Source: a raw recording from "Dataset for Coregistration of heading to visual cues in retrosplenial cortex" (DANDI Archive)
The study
The authors image calcium activity in the retrosplenial cortex of awake, head-fixed mice inside an air-floated circular chamber with visual cues on its wall. A motor turns the chamber, so heading relative to the cues changes while the head stays still. The study asks how this region aligns the sense of heading with visual landmarks.

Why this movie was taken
It is one of many recordings, from a session in which wall cues were swapped between recordings; lighting during the clip is not recorded. Female mouse SKKS090 (TITL-GCaMP6s, Slc17a7-Cre) expresses GCaMP6s in excitatory neurons; cell bodies and neuropil brighten when neurons fire. One two-photon fluorescence panel through a cranial window; 2.18 µm per pixel, field about 830 µm wide. The 180 frames span 0 to 53.7 s, about 0.3 s apart, each averaging 3 raw frames, so faster changes are blurred. The chamber is still until 3.8 s, then turns from 3.9 s to the end at about 21 degrees/s, returning to the starting heading at 21.4 and 38.6 s. It is an excerpt, binned 2x2, lightly smoothed, fixed contrast, without motion or bleaching correction; orientation may be rotated or mirrored.

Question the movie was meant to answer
Does the activity of individual retrosplenial neurons depend on heading relative to the chamber, and if so, how?

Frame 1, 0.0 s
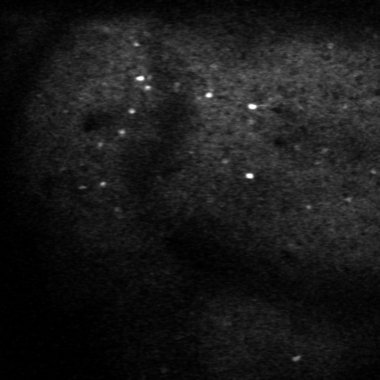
Excitatory neurons of the retrosplenial cortex are sitting in a mouse whose head and surroundings are both still, so one heading relative to the wall cues is being held. This cortex receives visual input and, as known from other work, dense input from the anterior thalamus, which carries head-direction signals (PMC10932540); recurrent connections probably help it combine them. When a neuron fires, calcium enters through voltage-gated channels, binds GCaMP6s and brightens the cell. The sensor decays over a second or more, so brightness trails spiking. Once the chamber turns, the cues sweep past a fixed head with little of the vestibular signal that real turning gives. That tests whether firing follows heading relative to the landmarks, provided the lights are on, which is not recorded.

At present activity looks sparse: about a dozen and a half cell bodies stand out, a few of them strongly, one with a thin process, probably a dendrite, leading away. Most of their neighbours merge into dim, grainy neuropil, the mesh of axons and dendrites, where small dark spots are probably quiet somata. Broad dark bands are probably surface vessels absorbing light, so dimness there need not mean silence. One frame cannot separate firing from high resting sensor or an unhealthy, calcium-loaded cell; only change over time, repeated at the same heading on each turn, can.

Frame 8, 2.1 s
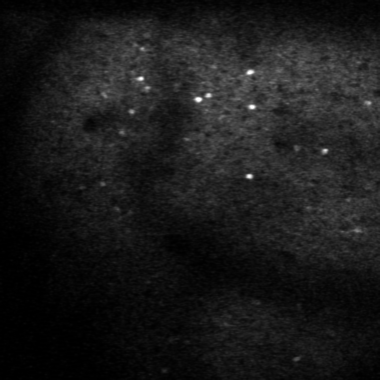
Retrosplenial excitatory neurons are changing which of them are active although the chamber has not yet moved, so heading relative to the cues cannot be the cause. From about 0.9 to 1.2 s, two cells in the upper central cortex start to brighten and climb until 2.1 s, one of them beside a neighbour that is dimming. A third cell farther along rises too, and a fainter one with a short process, probably a dendrite, appears by 1.8 s. This climb over about a second fits several spikes adding calcium faster than GCaMP6s releases it.

Several cells on the other side of the dark vessel band fade gradually, as expected if they fired before the recording and calcium is now being cleared. The bright lower central cell also loses about a quarter of its signal by 2.1 s, although the tissue is almost still. Its glow is therefore probably not a fixed resting signal, and its firing may be slowing.

Recurrent input, arousal, or eye or body movements could drive this turnover. Opposite changes in adjacent cells argue against a field-wide brightness change, though a small focus shift remains possible. Any heading tuning must stand out from this background.

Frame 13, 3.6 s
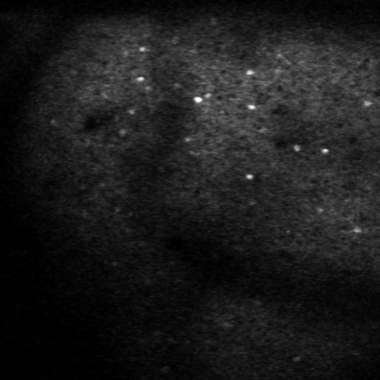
Retrosplenial neurons are still swapping activity in the last moments before the chamber moves, so this remains a baseline at a single heading. The two bright cells in the upper right of the central group dim slowly between 2.1 and 3.6 s, as does the smaller neighbour of the brightest cell. The lower central cell fades with them, to about half of its starting signal, so it too probably fires less. This gradual loss fits fewer spikes, with calcium being extruded and GCaMP6s releasing it. The brightest cell itself stays high, probably because it keeps firing, although display saturation could hide a modest fall.

Other neurons rise meanwhile. One beside a dark vessel-like patch brightens steadily from about 2.1 s, a fainter cell near the one with the process emerges by 3.0 s, and one at the upper edge of the left cluster, dark at the start, is clearly lit by 3.3 s. Their staggered timing argues against one shared arousal burst and suggests separate inputs. Cells already glowing now will carry that calcium into the first second or so of rotation, so early brightness there could reflect earlier firing.

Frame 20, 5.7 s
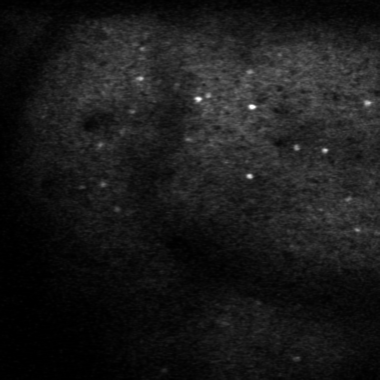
Retrosplenial neurons are reshuffling their activity as the chamber begins to turn, reaching roughly 38 degrees from the starting heading by 5.7 s. The two central cells that were dimming together now separate: the upper one keeps fading, continuing a decline that began before rotation, while the one below stops dimming and brightens from about 4.8 s, probably as a new run of spikes adds calcium. A cell toward the lateral edge of this group, already rising before rotation, is brightest by 4.8 s, and a faint one appears near the neuron with the process, which itself dims.

Across the vessel band, the uppermost cell loses much of its signal while three faint cells below emerge from about 5.1 s. These gains could reflect newly encountered headings, visual motion, or arousal and movement triggered by rotation; the left group's near-simultaneous appearance could also include a small focus shift. The brightest cell remains high through the change. The lower central cell, at about half its starting signal when rotation begins, partly recovers from 4.8 s but not completely. Neither yet shows heading dependence. Only repetition on later turns can separate these explanations.

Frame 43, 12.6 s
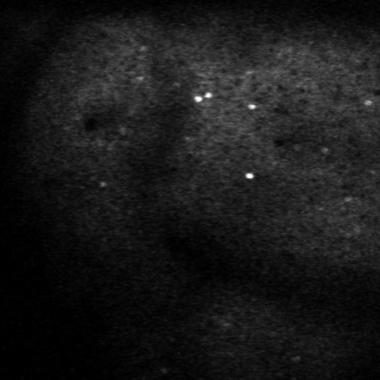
Retrosplenial neurons are handing activity from one set of cells to another as the chamber passes roughly half a turn, about 180 degrees from the start. The clearest gain is in the small neighbour of the brightest cell: faint until about 9 s, it climbs from 9.9 s (about 125 degrees) to 12.6 s, probably as repeated spikes build up calcium. It also glowed before rotation, so a single narrow preferred heading looks doubtful.

The central cell that brightened at rotation onset dims by 6.9 s, then partly recovers from 9.9 s. The tissue also shifts by about 3 µm at 9.9 s, but both gains outlast the shift. The cell beside the dark vessel-like patch and its lateral neighbour fade over several seconds, slower than one burst's calcium clearance, so their firing probably tapers. Several faint cells across the vessel band are also lost.

The lower central cell regains its starting brightness in under a second, between 6.6 and 7.2 s, and stays high. A fall and full recovery like this fits resumed firing better than a fixed resting signal. Elapsed time and behavioural state still change along with heading, so tuning remains unproven.

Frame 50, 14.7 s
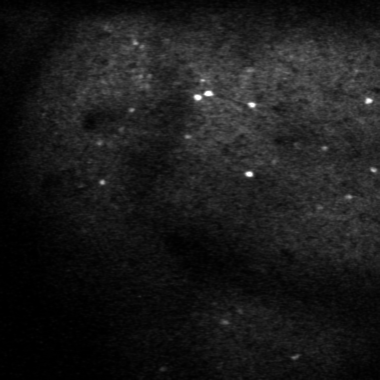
Retrosplenial neurons add activity between about 180 and 225 degrees from the starting heading, in both sustained and brief forms. The small neighbour of the brightest cell keeps strengthening through 14.4 s, so its elevated firing now probably spans about 90 degrees of turning, though slow calcium clearance broadens that range. By contrast, the upper central cell, probably the one that faded around rotation onset, flashes at 12.9 s and largely declines within about a second, as expected from a short burst. Since it also glowed at the starting heading, a single preferred heading looks less likely.

Across the vessel band, two faint cells emerge by about 13.8 s and persist. The lateral-edge cell and the dim cell just above the brightest pair instead rise and fall as the tissue shifts slightly, and a fine dark line, perhaps a capillary, sharpens at 14.7 s. Movement or refocusing may therefore explain part of their gain.

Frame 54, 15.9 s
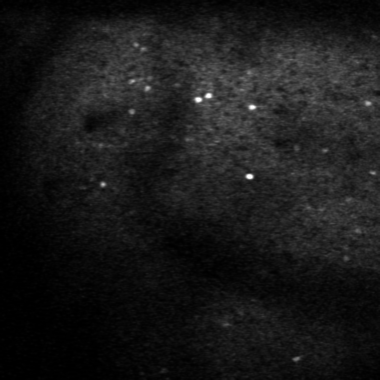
Much of the apparent change in retrosplenial activity here, at about 225 to 250 degrees from the starting heading, is probably brain movement rather than altered firing. Between 14.7 and 15.0 s the cells shift together by a few micrometres, the capillary-like dark line leaves focus, and a faint lateral cell loses most of its signal. That loss within one frame is faster than GCaMP6s normally releases calcium, so the soma more likely slipped out of the optical section. The lateral-edge cell and the dim cell above the brightest pair also fade by 15.3 s, supporting the earlier suspicion that focus contributed to their gain.

Across the vessel band, one cell brightens by 15.3 s and stays visible, and another emerges beside it by 15.9 s. New spiking could explain these staggered gains, but so could tissue entering focus. The brightest pair and the lower central cell stay high through the shift, consistent with sustained activity, although saturation could hide modest changes.

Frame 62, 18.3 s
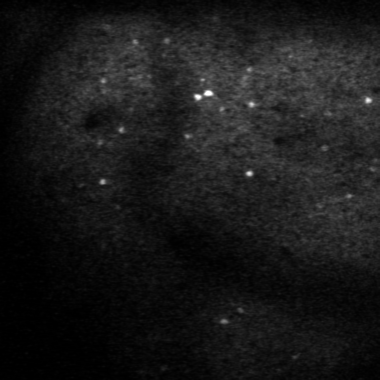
Retrosplenial neurons show some probable firing changes between about 250 and 295 degrees from the start, but brain movement mimics others. At 16.2 and again at 18.3 s the cells shift together by several micrometres. The lower central cell dims at both moments after recovering in between, while the far lateral-edge cell and two cells beyond the lower dark band brighten, so different depths are probably entering and leaving focus. The abrupt exchange of cells across the vessel band at 18.3 s, and two small cells appearing near the bright pair, fit this better than spiking.

The central cell that brightened at rotation onset instead fades steadily from 16.8 to 18.0 s, before the large shift, as expected if spiking slows and calcium is cleared. Across the vessel band, one cell appears by 16.8 s and persists through the later positions, so new firing is plausible there. The bright pair stays active, with the cell farther from the vessel band becoming the stronger one.

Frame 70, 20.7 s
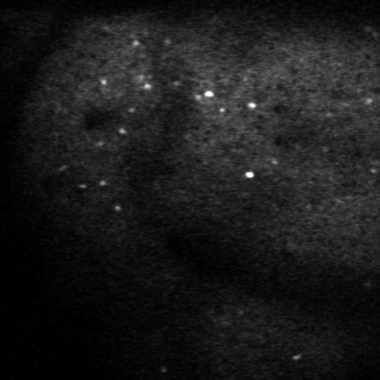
Retrosplenial neurons show a clearer exchange of activity as the chamber turns from about 295 to 345 degrees, nearly back to the starting heading. In the bright pair, the cell nearer the vessel band fades stepwise over about two seconds while its partner stays bright. A decline this gradual in one cell alone fits slowed spiking and calcium clearance better than loss of focus, and shows that its long glow was not a fixed resting signal. The small cell beside the pair, on the side away from the band, brightens by 19.2 s, stays up through 19.8 s and then weakens, probably a brief run of spikes.

Across the vessel band, several lower cells emerge from about 19.8 s and strengthen or persist, along with an upper one. New firing is plausible, but their shared timing also fits tissue entering focus. The lower central cell's quick recovery by 19.2 s, and one cell's abrupt appearance near the band at 20.7 s, more likely reflect movement. The second turn must show whether these changes recur at the same headings.

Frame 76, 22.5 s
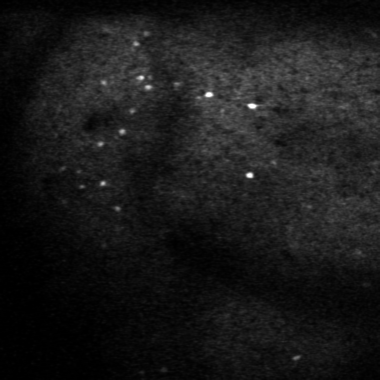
One retrosplenial neuron strengthens as the chamber passes the starting heading (about 345 to 20 degrees), giving the first hint of a repeat. The central cell, probably the one that brightened at rotation onset, jumps by 21.0 s and stays bright through 22.5 s, with thin extensions on either side, probably dendrites. A rapid rise that is then held fits a burst of spikes followed by continued firing or slow calcium clearance, though a small focus change could help reveal the processes. The same cell also partly recovered near 130 degrees on the first turn, so one repeat does not establish tuning.

Across the vessel band, an upper cell climbs from 21.0 to 21.6 s and remains bright, while its neighbour only dips briefly at 21.6 s, probably with movement. The small cell beside the bright pair and the pair's member nearer the band both fade over about a second or more, consistent with calcium clearing. The lower central cell stays high, still showing no clear heading dependence.

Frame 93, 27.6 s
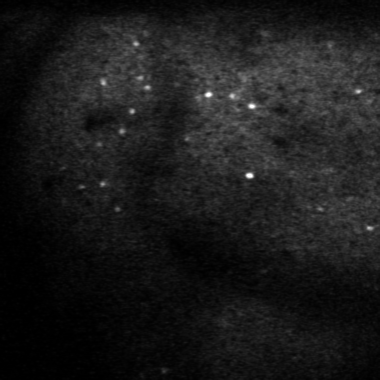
Most of the retrosplenial pattern does not repeat as the chamber passes again through about 25 to 130 degrees. The central cell offers a partial exception: it and its thin process, probably a dendrite, are strongest at 23.4 s; the process then fades and the soma loses about a third of its signal by 27 s. This cell also dimmed over these headings on the first turn, so firing may favour headings just past the start, but its lasting brightness leaves any tuning broad or uncertain.

By contrast, the upper central cell, the cell beside the dark vessel-like patch and the pair member nearer the band, all lit over these headings on the first turn, are now nearly dark. The pair member farther from the vessel band stays bright, although it was faint here on the first turn. New neurons join instead. One between the central cell and the pair appears by 25.2 s (about 80 degrees) and largely persists. A far lateral cell, silent until now, brightens from 24.0 to 24.6 s while the tissue is still and remains lit, better fitting a burst followed by further firing than a focus change. Heading alone therefore does not set which cells are active.

Across the band, one cell brightens by 26.7 s as several others weaken, while the lower central cell stays high.

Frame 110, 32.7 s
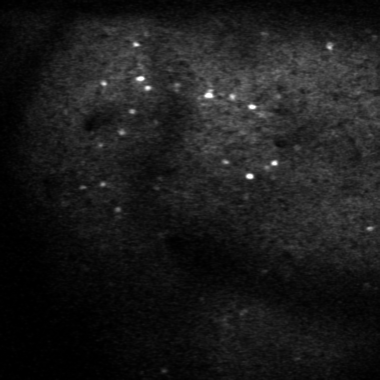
Retrosplenial neurons form a new active set between about 130 and 235 degrees of the second turn, with several gains looking more like firing than movement. Two somata near the lower central cell and an upper far-lateral neuron appear together at 28.5 s (about 150 degrees), as another lateral one disappears. The tissue shifts by about 2 to 3 µm then, so refocusing may have helped, but all three stay lit after it returns. The upper far-lateral neuron peaks at 29.1 s and fades by more than half by 32.4 s, as a run of spikes would; it was dark at these headings on the first turn. The soma lateral to the lower central cell strengthens to 32.7 s while the lower central cell stays steady, fitting added spikes.

Across the vessel band, an upper cell is faint at 30.0 s, then climbs from 30.9 to 32.7 s (about 200 to 235 degrees), its lower neighbour rising less. It was the lower neighbour that brightened near 235 degrees on the first turn, so the main riser is not repeating a response.

In the row beside the band, the nearest soma dims after 28.5 s, lowest at 30.9 s, just as the middle one is brightest, and recovers by 32.7 s, when a small companion appears against it. The farthest stays bright, its thin process, probably a dendrite, lighting again at about 28.5 to 29.4 s. This separation argues against uniform arousal.

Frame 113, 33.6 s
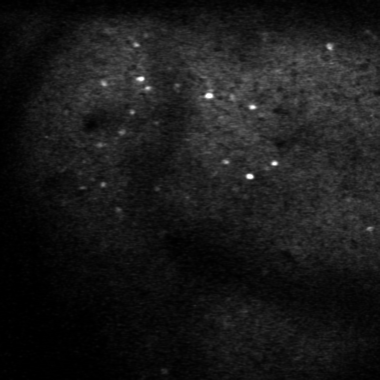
Several retrosplenial neurons are losing signal together between about 235 and 255 degrees of the second turn, probably through a mix of slowed firing and a slight focus change. The middle soma of the row beside the vessel band fades progressively over 0.9 s to a faint trace. That pace suits calcium clearing after spiking slows, whereas the nearest soma stays bright. The small companion against that soma largely disappears by 33.3 s, so its brief appearance may have reflected movement rather than firing.

Across the band, the upper cell that had been climbing stops rising but stays bright, while its neighbour and the uppermost cell dim. The first cell's signal therefore outlasts its neighbour's, as could happen if their inputs differ. However, several fainter cells there weaken too, and the dark vessel-like patch near the row loses definition, so tissue leaving focus could explain part of the shared decline. The lower central cell remains high, with saturation possibly hiding small changes.

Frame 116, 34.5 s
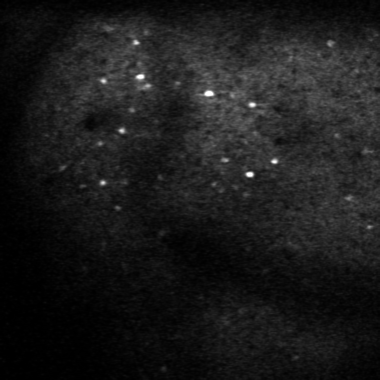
Two retrosplenial neurons across the vessel band probably raise their firing as the chamber turns from about 255 to 275 degrees, though the tissue is also moving. The soma just lateral to the dark vessel-like patch holds steady until 33.9 s, then climbs over the next two frames, while the nearest soma above it dims slightly. A lower cell in that group brightens by 34.2 s and stays up. Rises over a fraction of a second that persist fit new spikes loading GCaMP6s, and the opposite change in a neighbour argues against a uniform brightness shift.

Meanwhile all cells drift together by about 5 µm. Several faint somata emerge near the lower central cell and laterally, with a thin process, probably a dendrite, across the band, so new tissue is probably entering focus. Similar movement occurred near these headings on the first turn; if it recurs with rotation, repeated brightening could mimic heading tuning. The brightest cells stay high.

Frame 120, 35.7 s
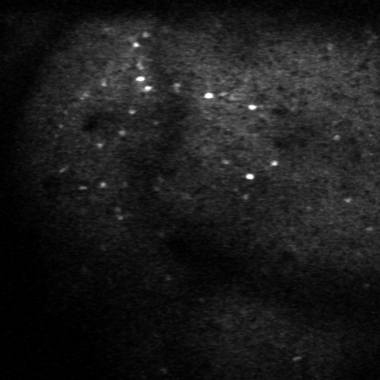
One retrosplenial neuron across the vessel band probably increases its firing as the chamber turns from about 275 to 300 degrees, while tissue movement alters the signal of many others. The small soma just below the bright upper cell strengthens over three successive frames from 35.1 s. That stepwise climb in one soma suits spikes loading GCaMP6s, although a gain from refocusing remains possible.

The soma near the dark vessel-like patch fades from 35.1 s, and the lower one weakens too. Their losses accompany a shared drift of about 5 µm, so the earlier reading of their brightening as new firing is now less secure. Faint somata appear near the band and a process-like streak beside its nearest bright soma, while others vanish near the lower central cell, as expected if the optical section changed. Cells also swapped abruptly near 295 degrees on the first turn, so heading-linked movement is a growing concern. The lower central cell stays high.

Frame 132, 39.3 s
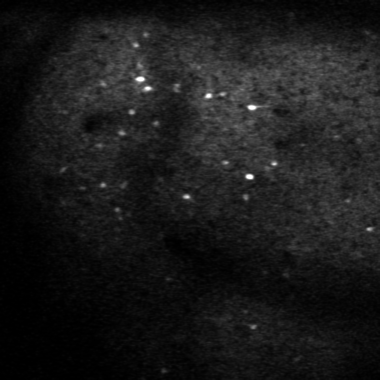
Retrosplenial neurons give a second possible repeat around the starting heading, as the chamber turns from about 300 degrees through it to about 15 degrees of the third turn. The farthest soma in the row beside the vessel band, probably the central cell that jumped near this heading on the last pass, strengthens by about a third around 37.5 s and its process, probably a dendrite, extends clearly by 38.7 s. This favours a broad heading preference, but the soma has stayed bright at every heading since that jump, and the tissue drifts about 3 µm and back around 36.9 s.

A neuron at the band's edge, medial to the lower central cell, climbs from a faint trace over about two seconds and stays bright, fitting sustained spiking; it showed nothing on the two earlier passes. Others jump together at 37.5 s, including one across the band and a small soma in the row, nearer the bright one than the middle soma that faded before 33.6 s, so refocusing probably contributes. The soma just medial to the lower central cell brightens with them, then fades within about two seconds, as calcium clearance would allow, and the row's nearest soma dims. The lower central cell stays high.

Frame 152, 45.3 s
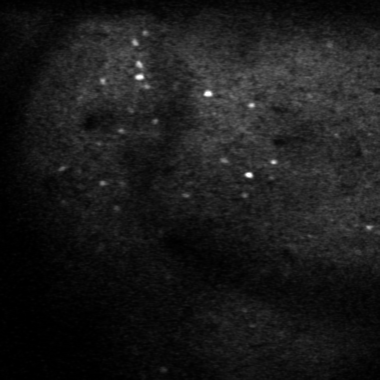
One retrosplenial neuron declines after the starting heading, in partial agreement with its last pass, as the chamber turns from about 15 to 140 degrees of the third turn. The farthest soma in the row beside the vessel band is bright with a clear process, probably a dendrite, until 40.2 s (about 35 degrees). The process then fades by 42.3 s while the soma dims in steps to less than half its signal by 45.3 s. A gradual loss fits slowing spikes and calcium clearance. On the second turn the process also faded first, but the soma lost only about a third and recovered by about 150 degrees, so a broad heading preference is only weakly supported.

Far laterally, the upper neuron that was bright near 150 to 170 degrees on the second turn emerges by 41.4 s, peaks near 42.3 s and fades by 44.4 s, plausibly a brief run of spikes. Here it comes near 60 to 80 degrees, so one preferred heading does not explain it.

Other changes look mechanical. At both 42.3 and 45.3 s the cells shift about 3 to 4 µm together, the small soma beside the row's nearest one vanishes and the band-edge neuron dims, both having returned in between. At 45.3 s the nearest soma's gain, and the exchange between neighbours across the band, are therefore suspect. The lower central cell stays high.

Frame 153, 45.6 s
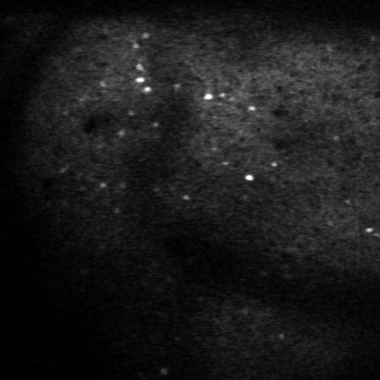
Brain movement, not a new firing pattern, probably explains most of the change in retrosplenial signal here, as the chamber turns from about 140 to 147 degrees of the third turn. All cells shift together by about 6 µm within one frame, undoing the displacement at 45.3 s and overshooting it slightly. The small soma beside the row's nearest one returns, with the row's earlier middle soma faint next to it, and the band-edge neuron partly recovers, while a soma below the lower central cell fades to a trace. That loss is too fast for GCaMP6s to release calcium, so different depths are probably entering and leaving focus.

Across the vessel band, the soma just below the brightest cell gains sharply as two upper cells dim. It only regains roughly the brightness it had before the 45.3 s displacement, so refocusing is enough to explain it, and the exchange at 45.3 s was probably mechanical too.

The row's farthest soma stays about equally dim across both positions, which modestly supports slowed firing behind its decline. The lower central cell remains high.

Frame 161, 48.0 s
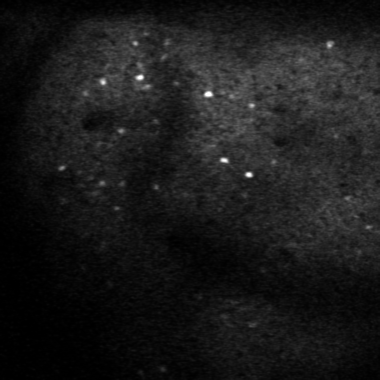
Several retrosplenial neurons probably change firing as the chamber turns from about 147 to 197 degrees of the third turn. A soma just medial to the lower central cell is faint at 45.6 s, brightens over the next two frames to 46.2 s and stays high, fitting spikes loading GCaMP6s. Far laterally, the upper neuron brightens sharply to a peak near 46.8 s (about 170 degrees) and then fades. Both cells also came on near 150 degrees on the second turn, a possible repeated heading response. Against tuning, both were dark here on the first turn and have been bright at other headings, near 40 to 80 degrees of this turn.

Across the vessel band, a soma on the far side of the brightest cell climbs until about 46.5 s and holds. The soma just below the brightest cell fades over about two seconds, as slowed spiking and calcium clearance would allow.

The small soma beside the row's nearest one, the row's farthest soma and the band-edge neuron also weaken gradually, the farthest extending its decline since the start heading. The shared shift of about 4 µm at 48.0 s comes after these changes, though slow focus drift could still contribute.

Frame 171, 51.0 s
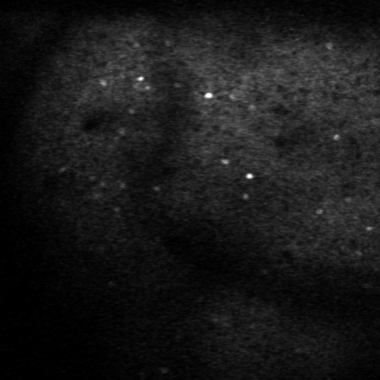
One retrosplenial neuron probably tapers its firing and another begins to fire as the chamber turns from about 197 to 260 degrees of the third turn. The soma just medial to the lower central cell, bright since about 150 degrees, weakens gradually over three seconds. That pace suits slowing spikes and calcium clearance, especially as the lower central cell stays high. The row's farthest soma continues to fade, to about a fifth of its strength near the starting heading. Far laterally, a faint soma brightens between 49.5 and 50.1 s (about 230 to 240 degrees) and holds while many neighbours dim, plausibly a burst followed by further spikes.

Focus probably explains other gains. The soma below the lower central cell, which faded at 45.6 s, returns at 48.6 s as several others appear across the tissue, and the row's original middle soma, last bright before 33.6 s, comes and goes.

By 51.0 s cells on both sides of the vessel band have dimmed together. A shared loss also occurred near 255 degrees on the second turn, so movement or refocusing linked to rotation remains a rival to heading tuning.

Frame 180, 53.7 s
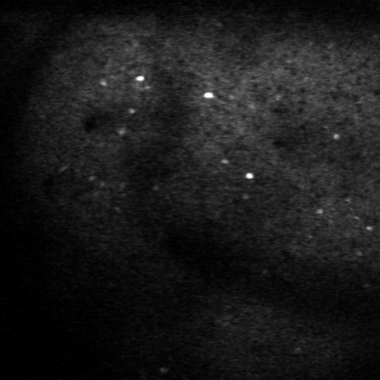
Retrosplenial neurons end the recording with one soma probably gaining activity and several losing it, as the chamber turns from about 260 to 315 degrees of the third turn. Across the vessel band, the brightest soma strengthens from about 51.6 s and stays up to 53.7 s, through two tissue positions, so added spikes are plausible. The fainter soma just below it weakens instead, as do the row's original middle soma, the soma below the lower central cell and the band-edge neuron. Far laterally, an upper soma fades over about two seconds. These slow losses fit calcium clearance, though shared focus drift could contribute.

Movement continues: at 51.6 and 53.4 s the cells shift about 2 to 4 µm and the lower central cell dims, recovering within a frame or two. It did likewise near these headings on the first turn, keeping rotation-linked motion a rival to tuning. One soma across the band brightens only in the last frame, so its cause is unresolved.

The row's farthest soma stays dim, although it was clearly bright over these same headings on both earlier turns. Heading alone therefore cannot set its firing. The clip stops just before the headings, about 335 to 345 degrees, where it rose on earlier turns, so whether that rise would recur is unknown.

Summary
Retrosplenial excitatory neurons receive visual and, as known from other work, head-direction input. Firing admits calcium and brightens GCaMP6s, which decays over a second or more, blurring activity across tens of degrees of turning. Activity was sparse and already shifting while the chamber was still (0 to 3.8 s), so internal state, movement or recurrent input probably contributes. In the bright pair beside the vessel band, the small cell rose from about 10 s and then stayed bright to the end, while its partner, the brightest at first, faded between about 18 and 22 s and never returned. The row's farthest soma jumped as the starting heading returned (21.0 s) and strengthened again there (37.5 s). It lost only about a third of its signal between, then faded to about a fifth by 51 s. Across the band, the upper of two neurons flared near 21.6 s, faded, climbed from 30.9 s and stayed bright almost to the end. The lower central cell halved by 3.0 s, recovered by 7.2 s and then stayed bright apart from brief dips. Shared tissue shifts of about 3 to 6 µm, notably at 14.7–15.0, 18.3, 42.3 and 45.3 s, mimicked firing changes in many cells.

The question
Not shown here. Most cells changed with elapsed time rather than heading: activity patterns grew less alike as time passed and did not become more alike after a full turn. The farthest row soma is one weak candidate, for headings near the start: strong with its process at 0.0, 23.4 and 39.3 s. Against this, it stayed bright through every heading of the second turn, and it was dim at 280 to 315 degrees on the third after being bright there twice. Two others, an upper far-lateral neuron and the soma just medial to the lower central cell, came on near 150 degrees on the second and third turns (28.5 and about 46 s). Neither did so on the first, and both were bright at other headings. The upper pair across the band is not a good candidate, since its upper cell stayed lit for about a whole turn. Fewer than three turns, state changes, unrecorded lighting and brain movement leave tuning unproven. Few tuned cells would be expected anyway: in freely moving mice about 12% of retrosplenial units were head-direction cells (PMC10932540).

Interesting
1. The farthest row soma's process glows at 0.0, 23.4, 29.1 and 39.3 s but not at 14.7 or 27.6 s, when the soma is still bright though somewhat weaker. Calcium may enter this probable dendrite only during stronger firing. Low confidence, because slight refocusing could hide it. Fast volumetric imaging with a calcium-independent red marker would test this.

2. Some neurons change across turns more than with heading. A far-lateral soma is absent at 0.0 and 14.7 s but bright at 27.6, 39.3 and 53.7 s, at very different headings, while several cells active before 20 s never return. The active set may be drifting with state or experience. Moderate confidence: the fine texture of the tissue stays similar, so a large focus change is unlikely, but a small drift could still hide single cells. Many turns with depth tracking, pupil and running measurements would separate them.

3. The lower central cell is bright at almost every heading. It could fire tonically, perhaps signalling something other than heading, or be calcium-loaded and unhealthy. It halved while the chamber was still and recovered in under a second around 7 s, so a wholly fixed signal is unlikely, but saturation hides later changes. Uncertain; unsaturated imaging with targeted electrical recording would decide.

